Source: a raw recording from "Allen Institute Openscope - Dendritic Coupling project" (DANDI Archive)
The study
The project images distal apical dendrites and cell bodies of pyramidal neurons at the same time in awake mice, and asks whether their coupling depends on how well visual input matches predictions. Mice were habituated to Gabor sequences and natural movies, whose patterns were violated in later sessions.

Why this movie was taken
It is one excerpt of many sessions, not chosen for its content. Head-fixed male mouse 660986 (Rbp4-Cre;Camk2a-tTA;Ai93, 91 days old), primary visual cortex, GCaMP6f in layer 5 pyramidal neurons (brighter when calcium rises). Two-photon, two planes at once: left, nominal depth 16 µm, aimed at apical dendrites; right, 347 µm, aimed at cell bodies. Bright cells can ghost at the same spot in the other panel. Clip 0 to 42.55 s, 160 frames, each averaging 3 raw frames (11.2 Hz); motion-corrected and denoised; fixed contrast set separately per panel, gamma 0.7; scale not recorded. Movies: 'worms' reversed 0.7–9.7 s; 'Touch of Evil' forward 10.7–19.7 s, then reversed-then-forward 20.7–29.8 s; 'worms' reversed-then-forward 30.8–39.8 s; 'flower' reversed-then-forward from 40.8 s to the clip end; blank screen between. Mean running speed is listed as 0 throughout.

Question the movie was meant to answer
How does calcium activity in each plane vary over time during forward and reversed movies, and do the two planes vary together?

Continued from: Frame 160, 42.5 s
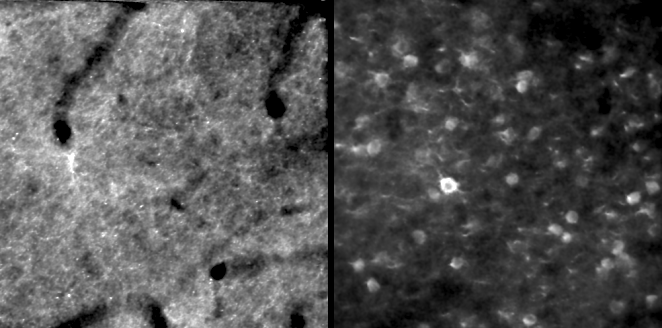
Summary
Layer 5 pyramidal neurons can link tuft and soma through back-propagating spikes and dendritic calcium spikes, so GCaMP6f may rise at both ends or only one. Here bright events were sparse, passing between single cells or small groups, on top of a diffuse signal in the felt of fine processes that rose and fell together in both planes. At 0.0 s one or a few tufts, and the upper cell of the touching pair, were clearing calcium before the first movie. During reversed 'worms', somata fired in turn, several together at 3.7 s, and long dendrites lit with deep somata at 8.8–9.6 s. During forward 'Touch of Evil', the touching pair burst in turn (11.8 and 13.1 s), and scattered branches lit at 14.5 s. At 15.5 s one soma and several superficial pieces rose together, and the same soma and pieces rose together again at 31.3 s. Both planes were also active at 23.3–23.8 s. Dendrites lit without a flaring soma at 18.2, 29.7 and 34.0 s; somata burst without a branch at 19.0, 33.2 and 36.7 s. At 42.3–42.5 s one soma and one superficial process brightened together.

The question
The movie answers this partly. Diffuse felt brightness varied together in the two planes (correlation about 0.92) with no measurable lag; the leak of bright cells between panels is too small to explain most of it, but a common imaging fluctuation is not excluded. Clips from this and other mice show a similar correlation (0.83–0.96). Bright events were more independent: stretches of dendrite usually lit and cleared within about a second, somata often decayed more slowly, and the planes coincided (8.8, 15.5, 23.5, 31.3, 42.3 s) or did not. The repeat at 15.5 and 31.3 s makes same-cell coupling likely for one pair; other pairings remain guesses. The felt brightened within about 1.5 s of all five movie onsets in both planes, by 6–16% superficially and 8–26% deep (about 1 chance in 80 for shuffled onset times). It did so again after all five onsets in a later clip of this mouse, though it was running then, and not consistently in clips from three other mice. Forward and reversed play showed no consistent difference, and the presumed reversals near 25.2 and 35.3 s drew no broad response. With so few presentations, direction effects remain unanswered.

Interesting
First, one tuft–soma combination repeated. The soma's two strong bursts coincided with the only two events in those superficial pieces, and the pieces were about three times brighter at 15.5 s, when the soma's event also looked larger. Earlier V1 work found that almost all tuft transients accompany somatic ones, whereas weaker somatic events often fail to reach the tuft (PMC6974354). I am fairly confident of this pair; tracing its trunk in a volume scan would settle it.

Second, the felt brightened after movie onsets in both planes, even when few somata fired. It peaked about a second after onset and then relaxed, and brighter tissue rose more, so a steady light leak from the screen does not explain it. In other work, V1 neuropil responds to visual stimuli more reliably than neighbouring cells (PMC5519560). Whether it reflects many weakly active dendrites or arousal is a guess; many repeats with pupil tracking would test it.

Third, the dendrites lit at 18.2, 29.7 and 34.0 s had no flaring soma in view. Given the earlier work, spiking by cells whose bodies lie outside the deep plane is more likely than tuft-only spikes, but these frames cannot show it. Sparse labelling and fast volumetric imaging would separate the two.

